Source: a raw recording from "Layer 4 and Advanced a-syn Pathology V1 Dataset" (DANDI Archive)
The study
Alpha-synuclein preformed fibrils, which seed Lewy-like aggregates, were injected into mouse primary visual cortex (V1). Neuronal calcium was then imaged in vivo, to follow layer 4 activity 3-6 months after injection and, in another mouse line, activity at an advanced stage of pathology.

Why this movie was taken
It is one of many recordings in the collection, not chosen for what it shows. It is a visual stimulation run (DG, read as drifting gratings) in live Scnn1a-Cre:GCaMP8s mouse 1004, 5 months after injection; whether this mouse got fibrils or was a control is not stated. GCaMP8s, mainly in layer 4 excitatory neurons, brightens when they fire; it does not label aggregates. Left: two-photon fluorescence. Right: dF/F of the same field against each pixel's 30th percentile in the clip, 0% (black) to +74% (white); fine speckle is noise and embossed edges are tissue motion. The clip has 150 frames, 0.4 s apart (0-59.6 s), each averaging 4 raw 10 Hz frames (272-871 of 1500), smoothed and rigidly aligned (largest shift 6 px). Averaging blurs fast events. Bleaching was not corrected. Stimulus times and scale are not recorded; the picture may be rotated or mirrored.

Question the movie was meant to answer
Which cells, if any, change in fluorescence during the run, when and where, and are any changes shared between cells or separable from tissue motion and noise?

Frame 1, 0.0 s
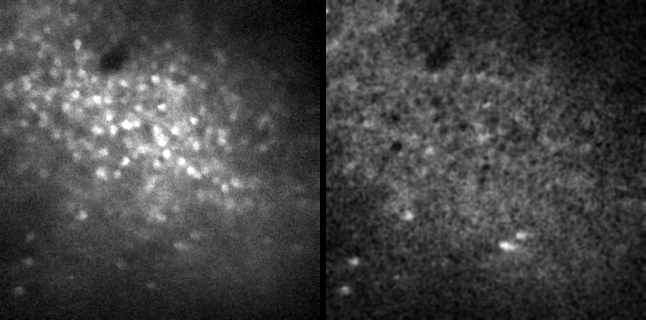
The field shows excitatory neurons in layer 4 of mouse V1, the main cortical target of visual input from the thalamus. In layer 4 generally, thalamic axons drive these cells, neighbouring excitatory cells amplify the input, and unlabelled inhibitory neurons limit it. Spikes let calcium in, so GCaMP8s brightens within a fraction of a second and then fades. Gratings should recruit cells according to their tuning, and the experiment asks whether seeded alpha-synuclein alters such activity. This mouse's treatment is unknown, so nothing here can be assigned to pathology.

Labelled somata crowd into an oblique band over hazy neuropil and thin out on both sides, probably because the imaging plane cuts layer 4 at an angle or expression is uneven. The dark gap at the band's edge is probably a blood vessel.

At this moment activity is sparse. About five cells in the thinly labelled flank stand out in dF/F, including an adjacent pair, and are probably firing or have just fired. Most bright band somata do not, so their resting brightness reflects indicator content and baseline calcium rather than current firing. A few dark, soma-sized spots are cells near or below their own baseline. The diffuse grey could be neuropil activity or simply brightness not yet lost to bleaching.

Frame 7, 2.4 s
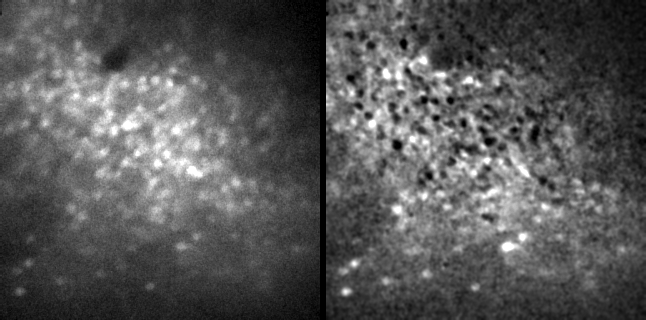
Single neurons fire on their own schedules here, until the tissue itself moves. One soma at the band's outer edge brightens from 0.4 s, peaks around 0.8-1.2 s and fades. A flank cell appears at 1.6 s, peaks at 2.0 s and dims by 2.4 s, while another flank cell active at the start has faded by 0.8 s. One mid-band soma also flashes at 2.0 s and is gone by 2.4 s. These separate rises and falls, each confined to one soma, are probably brief spike bursts.

The widespread change at 2.4 s is different. Dozens of band somata darken together while neighbouring spots brighten, the somata blur and a few extra flank cells appear. The brain has probably shifted in depth, perhaps as the mouse moved, swapping cells in and out of focus; a milder version came at 1.6 s. Rigid alignment cannot correct this, so it is not evidence of shared firing or inhibition, though real activity could be hidden in it.

Two corrections: some earlier dark spots may also reflect focus, and the diffuse signal falls and recovers, so bleaching alone cannot explain it.

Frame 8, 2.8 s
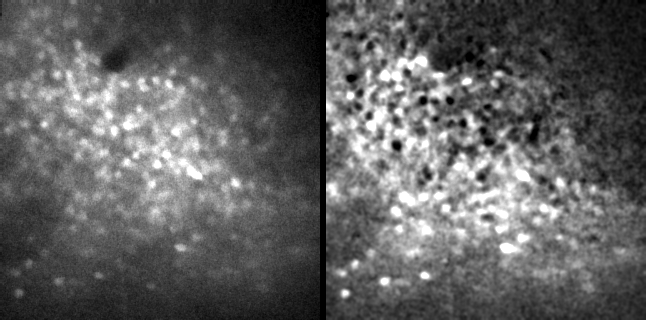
Many layer 4 neurons now probably become active together, on top of a tissue displacement that has not reversed. The somata look sharper than at 2.4 s, yet most of the dark dF/F spots stay where they were, so the brain seems to have settled at a shifted depth. A further focus change alone should trade gains for losses. Instead, about a dozen or more somata along the band's lower edge brighten within 0.4 s, two of them near the band's tip, and the neuropil between them rises too, without a matching new set of dark cells. That favours shared input, perhaps from a grating or an arousal change accompanying movement; without stimulus times these cannot be separated, and sharper focus may inflate the rise.

Recruitment is selective: two flank cells brighten while a nearby far-flank pair holds steady, and the sparsely labelled far side barely changes. The 2.4 s note may therefore have been too exclusive in attributing the change to motion, as shared activity could already have been starting.

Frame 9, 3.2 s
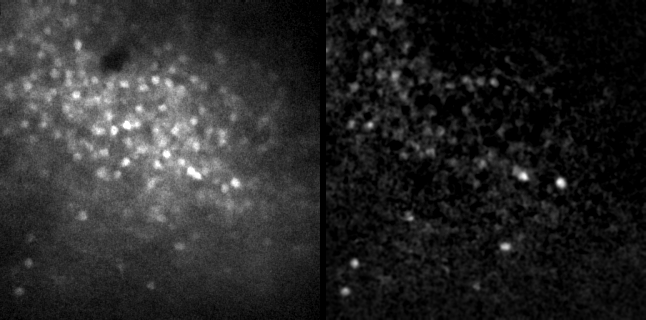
The brain has probably snapped back to its usual depth while shared activity fades, leaving only a few neurons with elevated calcium. Crisp somata refill the band, the dark patches lose their contrast, and dF/F falls most of the way to baseline across the field within 0.4 s, even on the sparsely labelled far side. Refocusing and the fall coincide, so displacement and waning shared input cannot be separated here. The tissue between the somata loses about a quarter of its signal and the somata only about a tenth, and GCaMP8s can decay quickly enough for such a drop, so the rise at 2.8 s probably mixed both.

Two flank cells that stood out at 2.8 s have vanished and were probably carried into the plane. Two others remain, as does a dimmer cell nearer the band, so these probably hold genuine activity. Two somata at the band's tip were already bright at 2.8 s and dim far less than their neighbours. They stand out because the rest falls, so they were probably firing before the tissue returned and are still clearing calcium.

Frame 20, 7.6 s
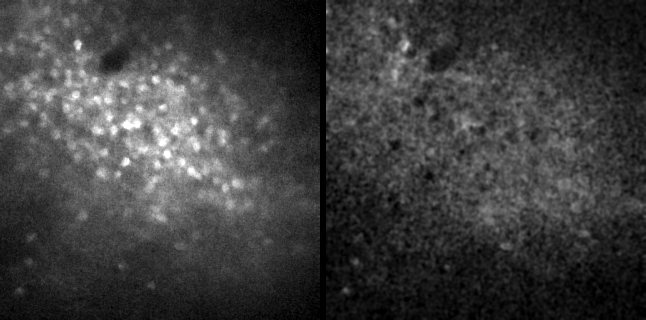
Layer 4 moves from scattered single-cell firing to a fluctuating signal spread through the neuropil. The band-tip somata and most flank cells fade by 4.8 s without obvious defocus, as calcium is cleared after a burst. Two far-flank cells flash around 5.2 s. One mid-band soma, the one that flashed at 2.0 s, stands out at 5.6-6.0 s and is gone by 6.8 s while its neighbours show nothing comparable, so it probably fired a separate burst.

The neuropil rises at 5.6-6.0 s, falls to near baseline at 6.8 s and is about a quarter brighter by 7.6 s. The extra light scales with local labelling, which argues against an even veil of stray light, and the somata keep their pattern and contrast, which argues against a depth shift. Shared input to dendrites and axons explains it better; in other V1 work neuropil signals are coherent over at least 200 µm (PMC5519560). Most somata look dark within it only because they gain a smaller fraction, about 16%, of an already bright resting signal. One soma beside the vessel rises well above this at 7.6 s, probably starting its own burst.

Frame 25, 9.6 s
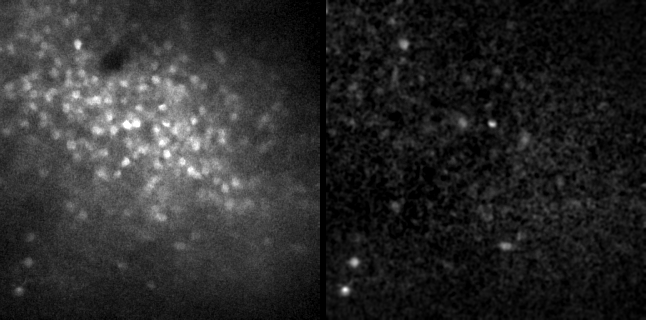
Shared neuropil signal gives way to firing confined to individual neurons. The neuropil stays raised, strengthens at 8.8 s, when it also reaches into the sparse flank, then falls at 9.2 s and is near baseline by 9.6 s. The somata stay crisp throughout, so the fall probably reflects fading shared input to dendrites and axons.

The single cells keep their own timing. The bright soma near the vessel peaks from 8.0 s and dims by 9.6 s. A mid-band soma and a flank cell peak around 8.8-9.2 s and then fade. A second band soma switches on at 9.6 s, while two far-flank cells rise from 9.2 s. Brightening against a falling background makes field-wide drift an unlikely cause, so these are probably separate spike bursts.

The soma that switches on at 9.6 s is the same one that flashed around 2.0 and 6.0 s. Bursts about 4 s apart could reflect a repeating stimulus, although three events are too few to show it.

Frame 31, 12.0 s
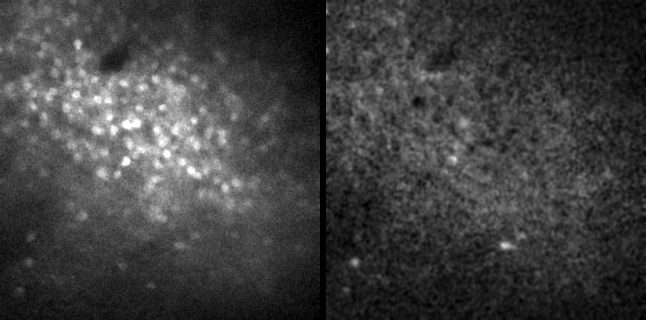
Layer 4 quiets as separate bursts end, then a shared signal returns through the neuropil. The band soma that switched on at 9.6 s peaks at 10.0 s, 4 s after its previous peak, and is nearly gone by 10.8 s, a rapid fall consistent with a brief burst and the fast decay of GCaMP8s. The two far-flank cells fade more slowly. One remains visible at 12.0 s, probably because it kept firing at a declining rate, although higher calcium load or slower clearance could also prolong it.

In the adjacent flank pair, one cell dims as its neighbour brightens at 10.4-10.8 s, then the first dominates again. This could be separate firing or a small focus shift.

The neuropil is near baseline at 11.2 s, then rises at 11.6 s and by about a fifth at 12.0 s. The somata keep their pattern and contrast, which favours shared synaptic or axonal activity over displacement. One lower-band soma brightens above this background, probably firing. Most somata do not stand out, because they gain a smaller fraction, about 16%, of their bright resting signal.

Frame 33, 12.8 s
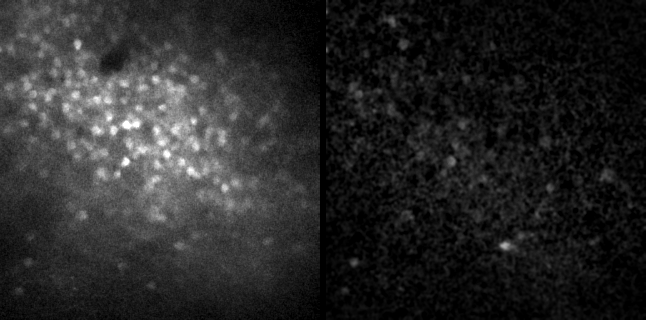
The shared neuropil signal collapses within 0.8 s, while calcium stays raised in a few neurons. It is weaker at 12.4 s and near baseline across most of the tissue by 12.8 s. This stepwise fall fits input to dendrites and axons stopping and fast GCaMP8s signal decaying. The somata hold the same pattern and sharpness throughout, so a depth shift is unlikely. The one sharply dark soma of 12.0 s had stayed near its own baseline while its surroundings rose, and it blends in again as they fall.

The dominant cell of the flank pair stays bright as the background falls, so it is probably still firing or clearing a large calcium load. The far-flank cell is fading. The lower-band soma also dims but still stands above its surroundings; part of its apparent decline is probably the loss of neuropil haze overlapping it. A soma beside the vessel becomes distinct at 12.4 s and remains so at 12.8 s, probably from weak firing of its own. Other faint somata may simply be unmasked by the darker background.

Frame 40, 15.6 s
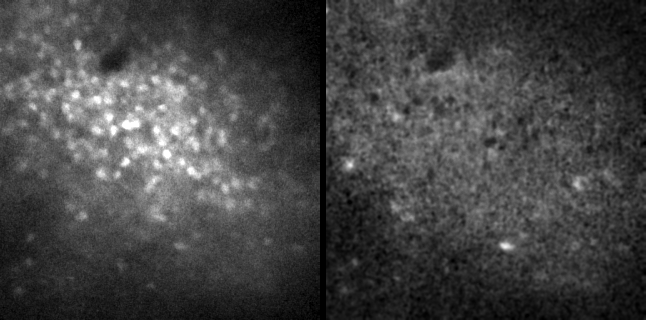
Shared neuropil activity in layer 4 probably rises twice here, separated by a quiet spell, while single neurons follow their own courses. The neuropil signal rises at 13.6 s, reaching even the sparse flank, falls to near zero at 14.0 s, creeps up, then jumps within 0.4 s at 15.6 s to about a third above that low. The extra light scales with local labelling and the somata keep their pattern and contrast, which favours synchronous input to dendrites and axons over stray light or displacement.

A band soma brightens from 13.2 s, peaks around 13.6-14.0 s and fades by 14.8 s, probably a brief burst. It is the soma that peaked near 2.0, 6.0 and 10.0 s, so it has now fired four times at 4 s intervals, as a neuron following a repeated stimulus would. A far-flank corner cell follows a similar course. A cell at the band's outer edge starts at 14.8 s, before the second rise, so its firing is probably its own. The flank pair's dominant cell dims through 14.4-15.2 s, then brightens with the neuropil, either from renewed firing or added haze.

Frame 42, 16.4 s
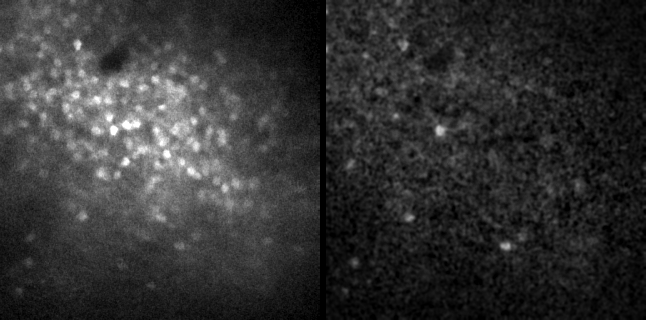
The shared neuropil signal fades again, and one band neuron switches on as it does. The neuropil barely weakens by 16.0 s, then loses about half of its rise by 16.4 s, when a modest signal remains over the tissue, clearest on the vessel side. Such a fall fits input to dendrites and axons ending and GCaMP8s decaying quickly. The somata keep the same pattern and sharpness, so the dark ones lose contrast mainly because the background around them dims.

A mid-band soma, at most faintly raised at 16.0 s, stands out strongly at 16.4 s. Because it brightens against a falling background while its neighbours do not, it probably fired a burst; faint lines beside it could be its proximal dendrites, but are close to noise. A soma beside the vessel appears at 16.0 s and persists. The flank pair's dominant cell stays bright, whereas two somata at the band's margins dim. Another flank soma becomes compact and distinct, through firing, refocusing or loss of haze.

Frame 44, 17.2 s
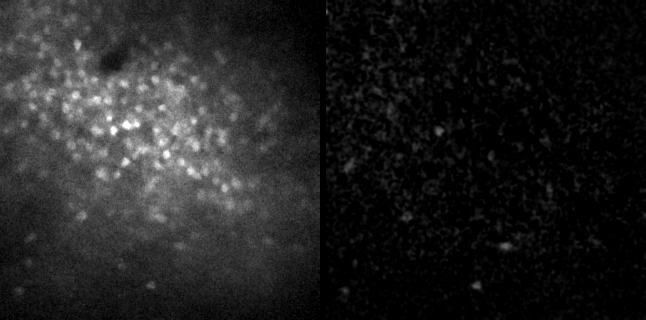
Layer 4 falls to one of its quietest states so far, as the remaining neuropil signal disappears and most individual bursts decay. The neuropil drops across the whole field by 16.8 s and stays low, with band somata still crisp, so input to dendrites and axons has probably waned rather than the tissue moving far.

The mid-band soma dims stepwise through 16.8 and 17.2 s, as expected if its burst has ended and calcium is being cleared; the possible dendrites beside it do not persist. The flank pair's dominant cell also declines but outlasts the haze, while the soma beside the vessel fades away.

One far-flank neuron switches on at 17.2 s against this dark background, probably firing independently. A nearby corner cell reappears weakly as another flank cell vanishes, so a small local focus shift remains possible there.

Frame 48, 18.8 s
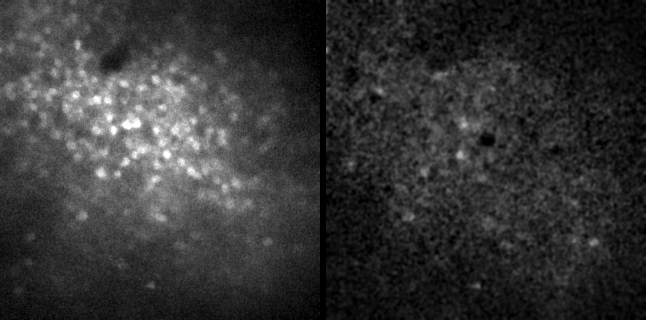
Layer 4 becomes quieter still, then the shared neuropil signal returns abruptly. The neuropil rises slightly at 17.6 s, drops to almost nothing by 18.4 s and climbs by about a quarter within 0.4 s at 18.8 s. It is the latest of several strong surges, after those around 8.8, 12.0 and 15.6 s, each 3-4 s apart, so a repeated drive such as a stimulus cycle is possible. The somata keep their pattern and gain contrast, so synchronous input to dendrites and axons explains this rise better than displacement. One mid-band soma looks sharply dark because it rises only from below its usual level back towards it.

Single cells are clearer before this. A soma at the band's lower edge appears at 17.6 s, peaks around 18.0 s and fades as the background falls, probably a brief burst. The far-flank neuron that switched on at 17.2 s peaks at 17.6 s, then decays slowly, while the flank pair's dominant cell is nearly gone by 18.0 s. Two mid-band somata and another flank cell stand out at 18.8 s, but firing is hard to separate from the field-wide rise.

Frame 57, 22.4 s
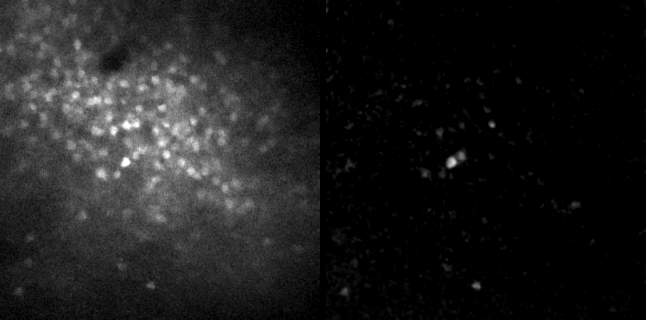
A small group of band neurons now fires strongly and keeps its calcium raised while the shared neuropil signal drains away. One of the mid-band somata left unresolved at 18.8 s surges at 19.2 s, then declines over about 3 s; the other fades in parallel. Both outlast the neuropil, which falls by about 20.0 s, hovers at a low level and is almost gone by 22.4 s, so firing is the better explanation for them.

The soma touching the first brightens from 20.0 s, rivals it at 21.2-21.6 s and dominates by 22.4 s. These different time courses suggest two neurons bursting in overlapping sequence, perhaps with different tuning, though neither a synaptic link nor some light spillover can be judged.

A third band soma flashes at 21.6-22.4 s and peaks near 22.0 s. It is the neuron that fired near 2.0, 6.0, 10.0 and 14.0 s, and weakly at 18.0 s, so it keeps a 4.0 s beat and is more likely driven by a repeating stimulus than carried into focus. A far-flank neuron last active at 17.6 s peaks with it at about 22.0 s.

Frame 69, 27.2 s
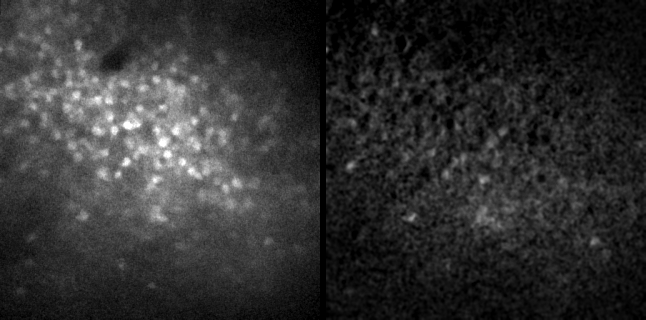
The touching band neurons end their long burst while shared neuropil activity comes and goes. The dominant cell dims faster, so the two match by about 24.0 s and are almost gone by 25.6 s. This decay over seconds suggests firing tapered off rather than stopped, since GCaMP8s alone would usually fall faster. Two nearby somata and a flank cell are raised around 23.2-24.0 s and then fade. A soma just beside the pair takes over at 25.6-26.4 s, probably firing separately.

The neuropil flickers rather than building steadily: a brief rise at 22.8 s is gone by 23.2 s, a weaker one comes at 24.0 s, and a broader one at 25.6-26.0 s falls by 26.4 s before the signal rises again at 27.2 s. A diffuse patch below the band survives the 26.4 s fall and remains at 27.2 s, so it is a more local signal, probably an active neuron just outside the focal plane or a cluster of active processes. Many band somata look dark in the 27.2 s rise, as cells would that gain less in proportion than the tissue between them; slight displacement is also possible. The flank cell reappears then, making firing and refocusing hard to separate.

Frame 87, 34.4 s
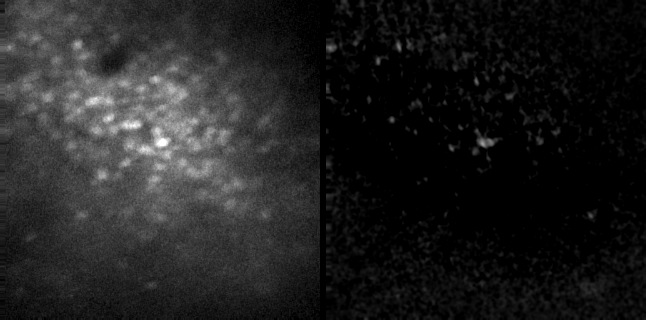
Individual layer 4 neurons keep firing on separate schedules until strong tissue movement corrupts the signal. The patch below the band, raised from 27.2 to 30.8 s while the neuropil rises and falls around it, resolves partly into compact spots, favouring active neurons near the focal plane. A flank cell surges at 30.0 s, then fades over about 2 s. Another flank cell stands out at 31.6-32.0 s, when neuropil rises almost everywhere with somata still fairly crisp, consistent with shared input.

The tissue smears at 32.8 s, partly refocuses by 33.2-34.0 s and smears again at 34.4 s. One mid-band soma surges by 32.8 s and peaks near 33.2 s, while a soma beside the vessel peaks at 34.0 s. Both stay compact and far exceed their surroundings in the refocused frames, so they probably fired. At 34.0 s two flank cells flash as well, one of them the cell active at 22.0 s. At 34.4 s dF/F falls to zero or below across much of the band and adjoining flank. This is mostly movement, perhaps from the animal, rather than inhibition. The mid-band soma remains raised but distorted, so the size of its fall cannot be trusted.

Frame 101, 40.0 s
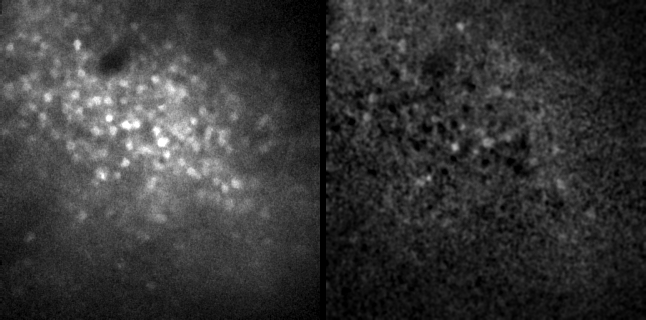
Layer 4 regains focus after the movement and stays quiet, with separate bursts continuing, before shared neuropil signal returns. The somata are sharp again by 35.2 s, but their pattern does not fully match that before the movement, so the brain has probably settled at a slightly different depth. The near-zero dF/F at 35.2 and 37.2 s may reflect this new plane as well as quiet neuropil.

The mid-band soma fades through 38.0 s, then brightens again at 39.2 s, probably firing a second burst. A soma close beside it stands out at 36.4 s as the first dims, then fades, and a third nearby appears at 39.2 s and persists. Another soma beyond the vessel also peaks at 36.4 s, while a pair at the band's lower edge becomes distinct at 37.2 s.

The neuropil starts rising on one side of the band by 39.2 s and spreads widely by 40.0 s, with the somata still sharp, which favours shared input to dendrites and axons. Many somata look dark within it, yet they also brighten, by about a fifth against more than a quarter between cells, so their darkness does not mean they are silent.

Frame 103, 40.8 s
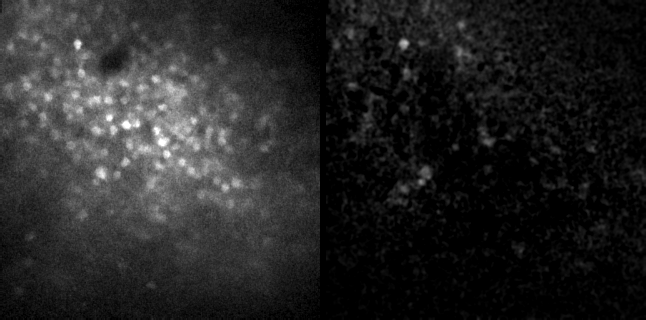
The shared neuropil signal collapses while a few neurons keep or gain calcium. It falls substantially by 40.4 s and is near baseline across the lower band and sparse flank by 40.8 s, lingering weakly on the vessel side. Input to dendrites and axons has probably waned there, with GCaMP8s decaying quickly. Somata remain crisp, so a large depth shift is unlikely, but the irregular dark patches and two somata near the band's tip that brighten only at 40.4 s suggest some displacement.

A soma beside the vessel switches on at 40.4 s and stays bright at 40.8 s, probably a burst of its own because it rises as its surroundings fall. Next to the lower-edge pair, a neighbouring soma becomes distinct at 40.8 s, though firing, refocusing and loss of haze are hard to separate. The mid-band soma nearly disappears, consistent with its second burst ending, while the third soma nearby dims more slowly.

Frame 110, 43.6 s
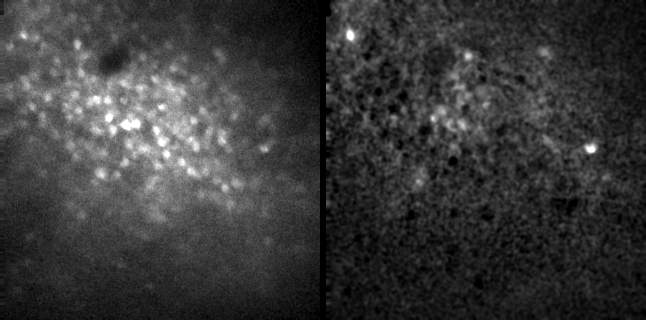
Layer 4 drains to near silence, then a few neurons fire strongly as shared neuropil signal returns. The soma beside the vessel and the somata near the lower-edge pair dim stepwise, and by 42.4 s almost nothing stands out. The somata stay crisp, so this is probably real quiet, with bursts ended and calcium cleared.

A soma beyond the vessel brightens at 42.8 s, before the neuropil rises at 43.2 s and again at 43.6 s, so it probably began firing independently. A cell off the band's outer edge appears at 43.2 s and surges at 43.6 s, when a cell in the far corner on the vessel side also jumps. Both are compact and far exceed their surroundings, which favours bursts, possibly triggered by the same input.

The neuropil rise scales with local labelling and the somata gain brightness too, by about 17% against 23% between cells from 42.4 to 43.6 s, consistent with shared synaptic drive. The many dark somata partly reflect that difference. A crescent-shaped mid-band signal at 43.2 s and a jagged field edge still suggest some displacement, so firing in the mid-band cluster is less certain.

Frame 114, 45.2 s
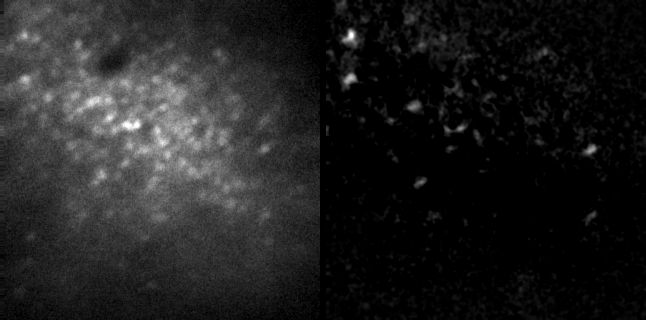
Brain movement overtakes the calcium signal again, in steps. At 44.0 s dozens of band somata darken together while the tissue between them stays raised, as when defocus spreads soma light into its surroundings. By 44.4 s the somata are crisp and the neuropil signal is lower, so the tissue had probably returned while shared input was fading. Somata then soften and smear, and dF/F falls to zero or below, first in the lower band and adjoining flank at 44.8 s and almost everywhere at 45.2 s. Displacement, probably from the animal moving, explains this better than abrupt inhibition.

The far-corner cell and the cell off the band's outer edge stay raised throughout, supporting genuine bursts, though their fluctuations cannot be trusted. A second corner cell emerges at 44.8 s and strengthens by 45.2 s, through firing or entry into focus. The mid-band crescents now hug dark somata, so they are mostly displaced cell edges, weakening the case for firing there.

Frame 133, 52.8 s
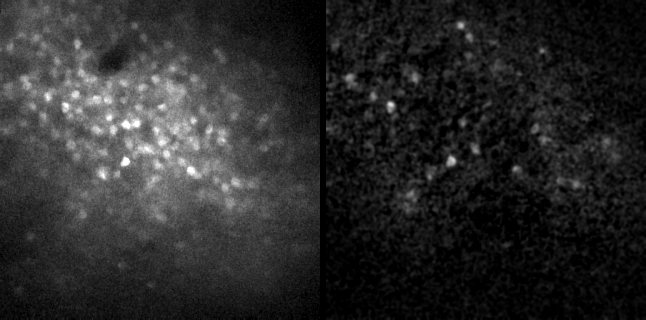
Layer 4 regains focus in a quiet state, passes through two swings of shared neuropil signal, and ends with a group of separately bright neurons. By 46.4 s the somata are crisp and the mid-band crescents are gone, supporting displaced cell edges as their cause. Two corner cells and the cell off the band's outer edge stay compact, then fade by 50.4 s as calcium is cleared. The second corner cell therefore probably fired rather than merely entering focus. Because dF/F stays near zero despite good focus, the 45.2 s note probably gave too little weight to real quiet.

The neuropil rises broadly at 48.8 s, is nearly absent at 50.4 s and rises again at 51.6 s, suggesting shared input, although embossed texture at 51.6 s shows some displacement.

A lower-edge soma and a vessel-side band soma, faintly raised at 51.6 s, strengthen by 52.8 s while the neuropil weakens, so both probably fire. Several dimmer cells also emerge, including two beyond the vessel; firing, refocusing and loss of haze are harder to separate there.

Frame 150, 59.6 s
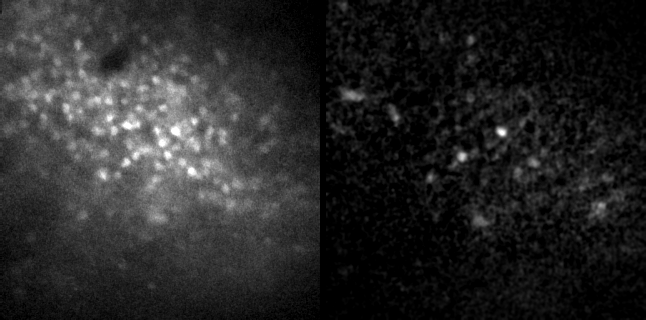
Layer 4 ends the run with firing moving between a few band neurons. At 54.0 s neuropil dF/F drops to near or below zero and scattered somata stand out, including two far-flank cells. The somata stay sharp and hold their pattern, and five of these cells also brightened together at 22.0 s, so coordinated firing explains this better than depth movement. One is the mid-band soma with the 4.0 s beat, which is back on it at 54.0 s and again, weakly, at 58.0 s. A repeated stimulus is the likely driver. A small shift may follow at 54.4-54.8 s.

The lower-edge soma is prominent again at 55.2 s and then dims: a neighbour is brightest at 56.0 s, and a soma between them is clear by 57.2 s, dominates by 58.4 s and stays bright. This soma and the lower-edge one are the touching pair of 19-25 s, now bursting in the opposite order. One cell beyond the vessel peaks at 56.0-57.2 s, probably firing.

The neuropil rises broadly at 56.0 s and falls within 0.4 s, consistent with brief shared input. By 59.6 s it recovers modestly as one mid-band neuron surges, probably in a strong burst. Diffuse patches below the band and in the flank may be active cells just outside focus.

